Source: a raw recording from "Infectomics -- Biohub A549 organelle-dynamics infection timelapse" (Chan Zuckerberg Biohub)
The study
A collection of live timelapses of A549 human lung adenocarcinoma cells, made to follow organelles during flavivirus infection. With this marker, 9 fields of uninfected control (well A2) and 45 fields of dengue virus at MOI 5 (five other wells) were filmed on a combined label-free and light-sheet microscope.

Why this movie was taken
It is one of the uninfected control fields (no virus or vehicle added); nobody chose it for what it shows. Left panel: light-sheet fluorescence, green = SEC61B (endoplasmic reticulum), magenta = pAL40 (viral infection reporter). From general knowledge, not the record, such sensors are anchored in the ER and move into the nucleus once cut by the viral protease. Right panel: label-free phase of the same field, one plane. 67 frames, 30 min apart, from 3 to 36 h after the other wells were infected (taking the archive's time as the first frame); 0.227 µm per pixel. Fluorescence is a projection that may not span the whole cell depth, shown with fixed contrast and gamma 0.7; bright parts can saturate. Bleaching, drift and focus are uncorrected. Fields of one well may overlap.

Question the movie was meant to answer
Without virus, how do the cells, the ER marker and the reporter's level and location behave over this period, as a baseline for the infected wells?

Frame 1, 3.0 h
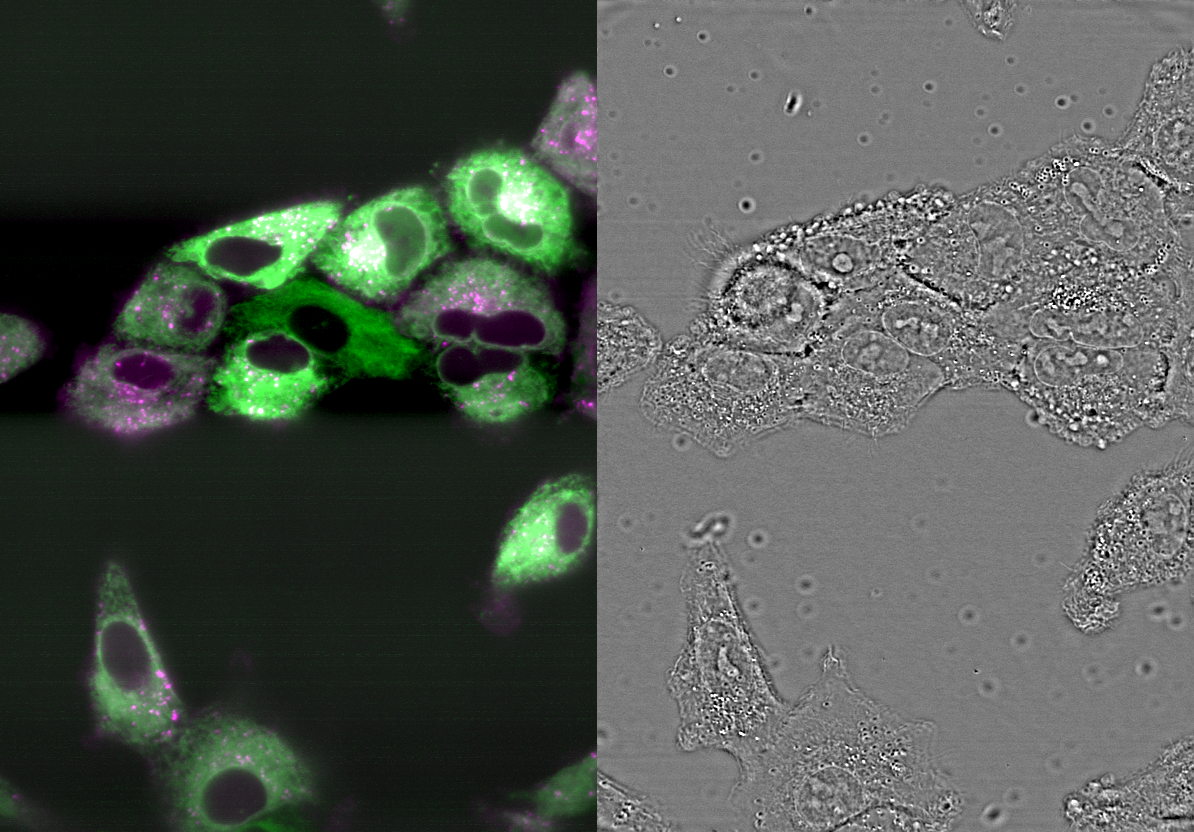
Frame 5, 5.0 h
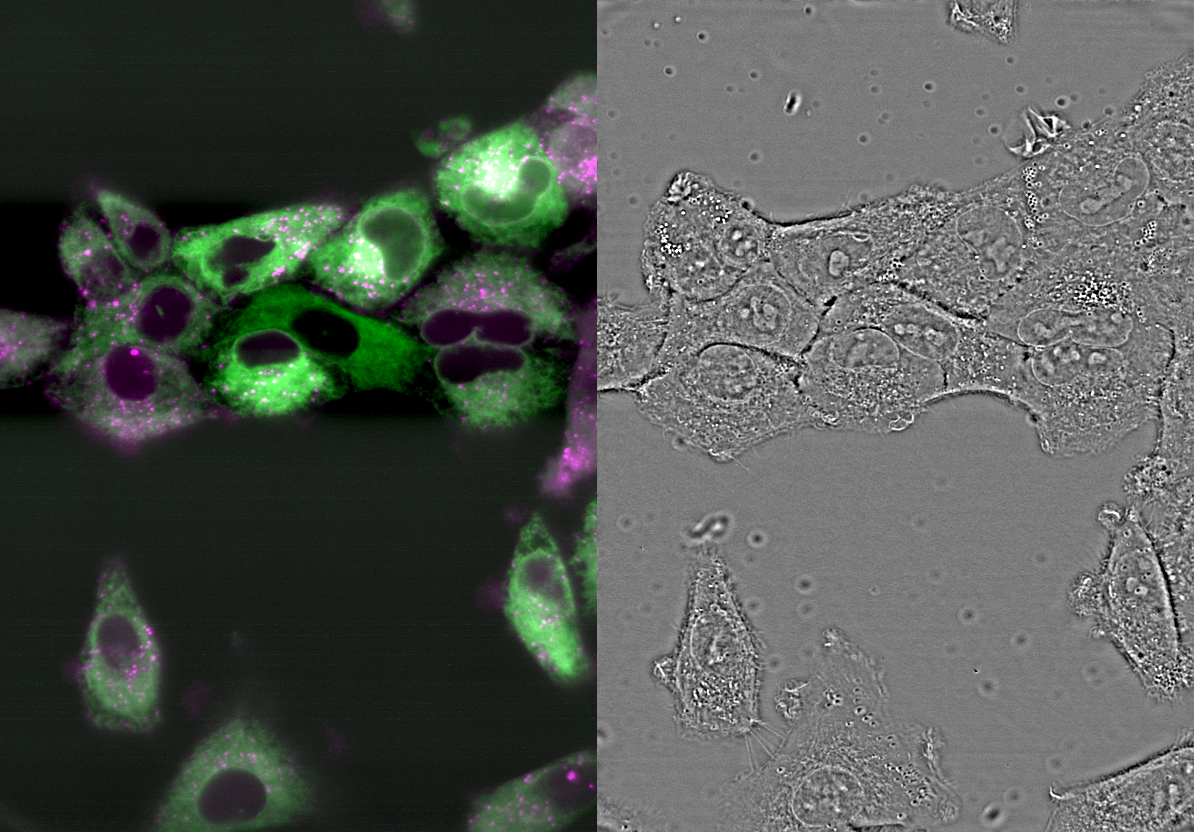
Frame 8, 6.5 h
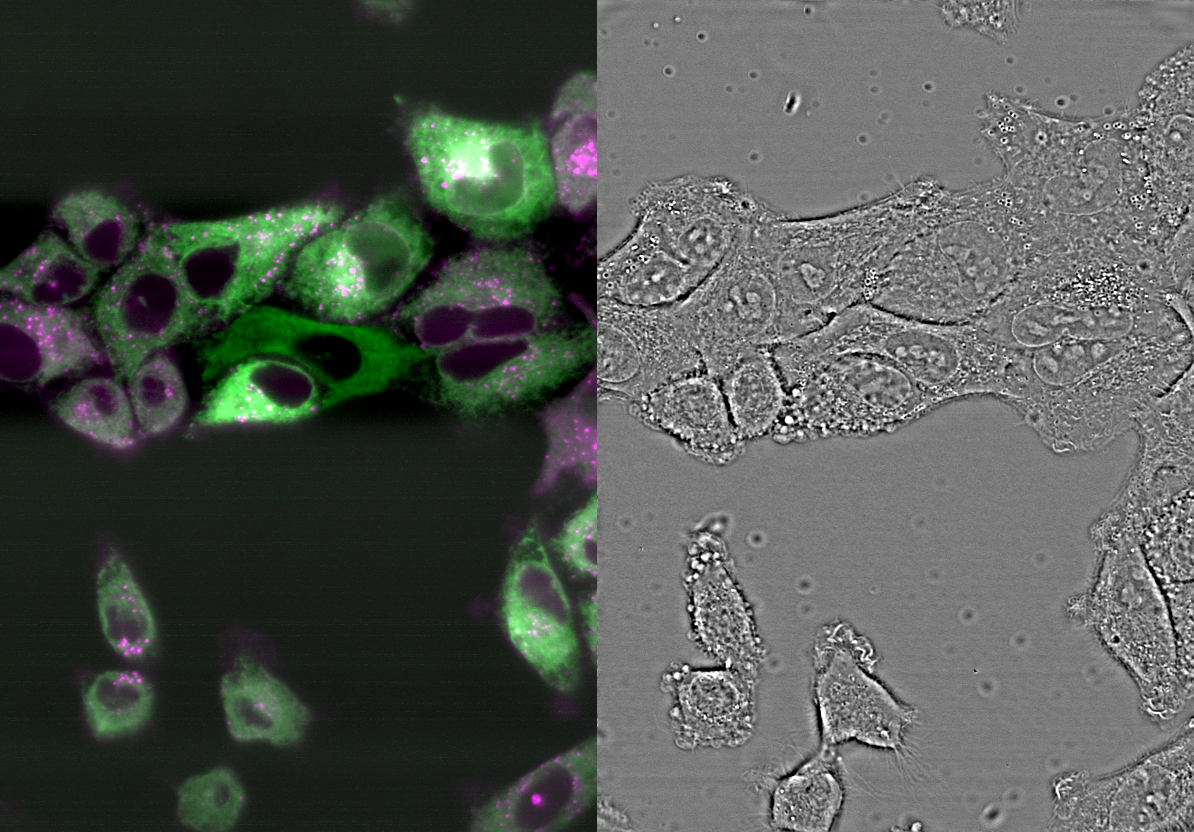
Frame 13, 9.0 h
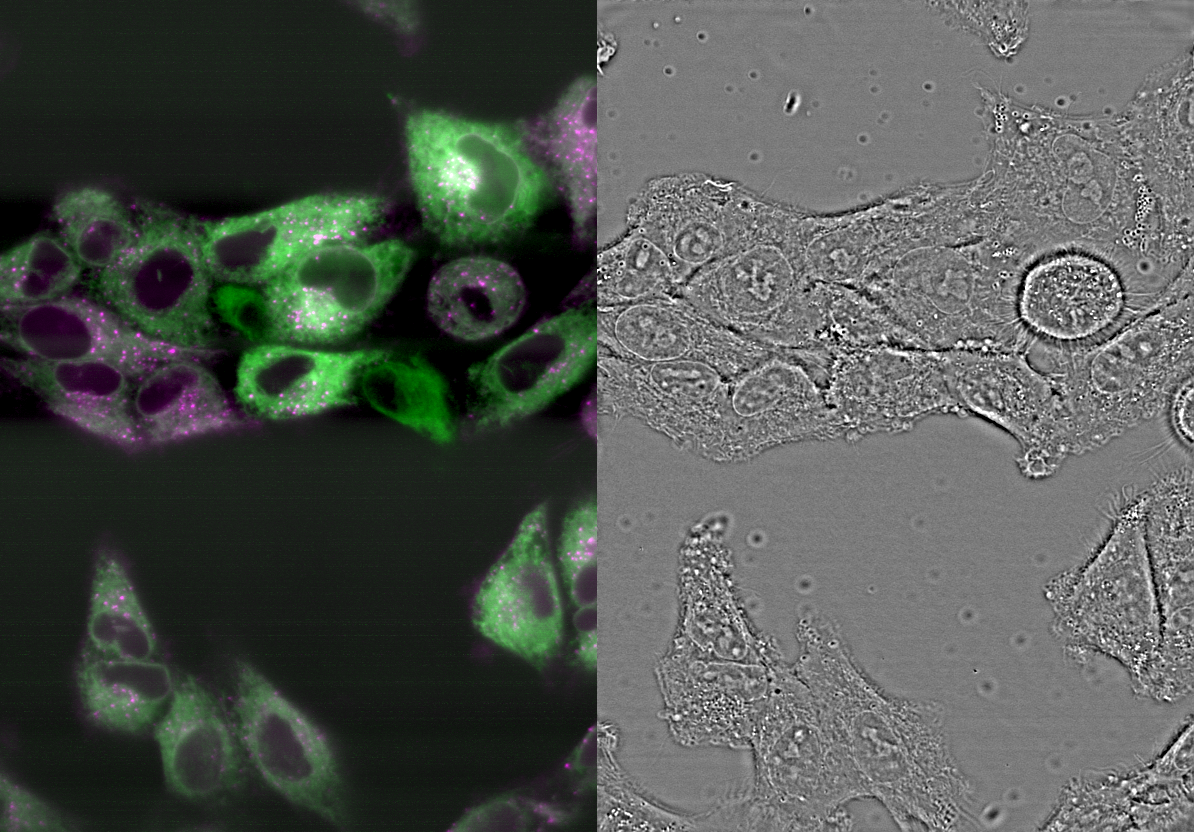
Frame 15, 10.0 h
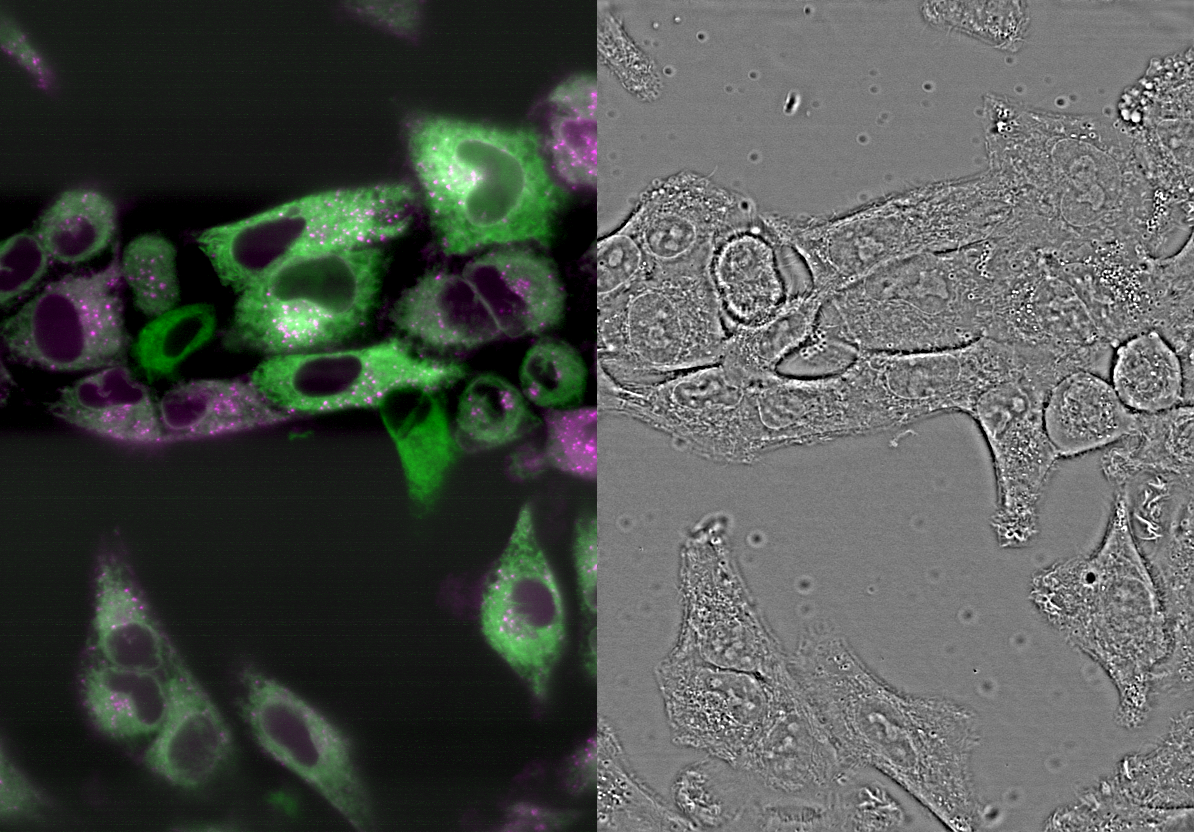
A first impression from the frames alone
Nuclear SEC61B haze is a heritable trait of some bright families and not of others. Seen: the upper-corner and middle bright cells have a clear SEC61B veil inside a sharp nuclear envelope. Their daughters show it as soon as their nuclei re-form (17-17.5 h) and keep it to 36 h. An equally bright, flat neighbouring lineage keeps black nuclei through its own division. The two haze-positive mothers also enter mitosis within about half an hour of each other, so they may be sisters. Known: SEC61B is tail-anchored in ER membrane and should not be free in nucleoplasm. Inference: these families may carry free tag, a truncated fusion, or tail-anchored SEC61B that reaches the inner nuclear membrane. A clone-specific transgene insertion would explain the inheritance. If so, the line is mixed, and nuclear SEC61B cannot be used as a uniform correction for overlying cytoplasm.

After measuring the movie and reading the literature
Some cell families carry ER marker inside nuclei
In this uninfected culture, some families of cells have part of the green 'ER' label inside the nucleus and both daughters keep it after division, while equally bright neighbouring families do not; a mixed cell line in which some cells also make a loose form of the label is the likeliest, but untested, cause.

What cannot be tested here comes first: there are no z-stacks, FRAP, blots, sorted clones or construct details, so neither the molecule nor the genetic cause is shown.

SEC61B is a tail-anchored subunit of the ER translocon, so a tagged version should outline the nucleus and leave its interior dark (established knowledge). In two families of this uninfected field it does not. The upper-corner and middle cells have a smooth green signal inside a sharp envelope, and 4 of 4 daughters keep it. Two equally bright families, one of them not noticed by the first reader, have nearly empty nuclei, as do 4 of 4 of their daughters. At frame 48 the negative spindle daughters have the brighter cytoplasm, so brightness alone does not set the trait. One detail needs softening: the upper pair show haze at once, while the middle pair start weak and strengthen over about four hours, and their mother's level also varied.

Projection is the obvious alternative, since ER over or under a nucleus would also look like haze. The phase panel tests this. In the two families, haze was dimmer at nucleoli in 23 of 27 readings by a shifted-image control, against 1 of 31 in negative nuclei, but those are repeats of few nuclei. I therefore ran it on separate nuclei in three other uninfected fields, classed by eye beforehand: 14 of 17 positive nuclei passed and 1 of 39 negative ones did. In an infected field 0 of 3 positive and 3 of 11 negative nuclei passed, so the claim is limited to uninfected cells. Neither overlying ER nor an inner-membrane sheet should follow nucleoli. A soluble green species in the nucleus is the best reading; this favours the reader's free-tag or truncated-fusion option over the inner-membrane one.

Both kinds of cell are seen in 4 of 5 other movies, and 4 further positive divisions gave 8 of 8 positive daughters by eye. The culture is thus mixed for this trait. Nuclear level across all cells is a spread rather than two peaks, partly because the background is clipped in some rows. One generation cannot separate a clonal transgene difference from expression memory or sharing of a long-lived pool.

The nearest paper opened, a dengue reporter study (PMC9640912), scores infection against ER-marker signal in the nucleus; with this line such a ratio would differ between families. A soluble by-product in part of a reporter line is ordinary biology, so the value is mainly a quality-control warning.

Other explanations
1. ER above or below the nucleus in the projection (about 10% as main cause). For: it does occur as grainy veils. Against: veiled haze-negative nuclei at similar brightness do not follow nucleoli (frame 48, r = +0.18); 1 of 39 versus 14 of 17.

2. SEC61B at the inner nuclear membrane (about 5%). For: a tail-anchored protein can reach it by diffusion (PMC6359192). Against: a membrane sheet should not dim at nucleoli; FRAP would be needed to exclude it.

3. Failed insertion of overexpressed SEC61B (about 15%, a version of the soluble explanation). For: haze-positive cells are often among the brightest. Against: two families as bright lack haze.

4. Reporter bleed-through (about 1%). Against: magenta is low in the middle family's nuclei while green is high and shows no consistent match with nucleoli (r from -0.45 to 0.45).

5. Out-of-focus light or optical dimming by nucleoli. Against: the haze-negative nuclei under the same optics show no match. A small optical part is not excluded.

6. Infection: not the cause in this well, which received no virus.

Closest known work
Nearest opened: PMC9640912 (passages read), an ER-anchored dengue protease reporter with an ER marker in U2OS cells. Same: infection is scored as reporter relative to ER signal inside the nucleus, so a nuclear haze of the ER marker would bias it. Differs: a KDEL marker said to stay in the lumen; no haze-positive families in the passages read. Left as new: the inherited, nucleolus-avoiding nuclear signal in some families of this SEC61B line.

PMC6359192 (passages read): tail-anchored LRRC59 reaches the inner nuclear membrane by diffusion; Sec61β is named as a typical tail-anchored protein. Membrane pool, no mixed population.

PMC4582399 (passages read): GFP-Sec61β is a well-established ER marker; TRC40 depletion did not move it to the cytosol, which speaks mildly against easy insertion failure.

PMC11037917 (passages read): random lentiviral integration of a split tag fragment gives heterogeneous expression. Level, not nuclear location; the tag used here is unknown.

PMC10964699 (opened): abstract on unwanted random transgene integration; passages read did not cover localisation.

PMC5587084, PMC12393879 (abstracts only).

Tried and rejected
Automatic flood segmentation of nuclei leaked in some frames; replaced by small discs and ray peaks. A two-peak split by N/C at frame 60 did not emerge. Refilling after mitosis, meant to size the soluble species, differed between families and was spoiled by seed errors and the clipped band. The nucleolus test failed in the infected field (0 of 3; haze-negative 3 of 11). Searches for a paper on haze-positive subclones found none.

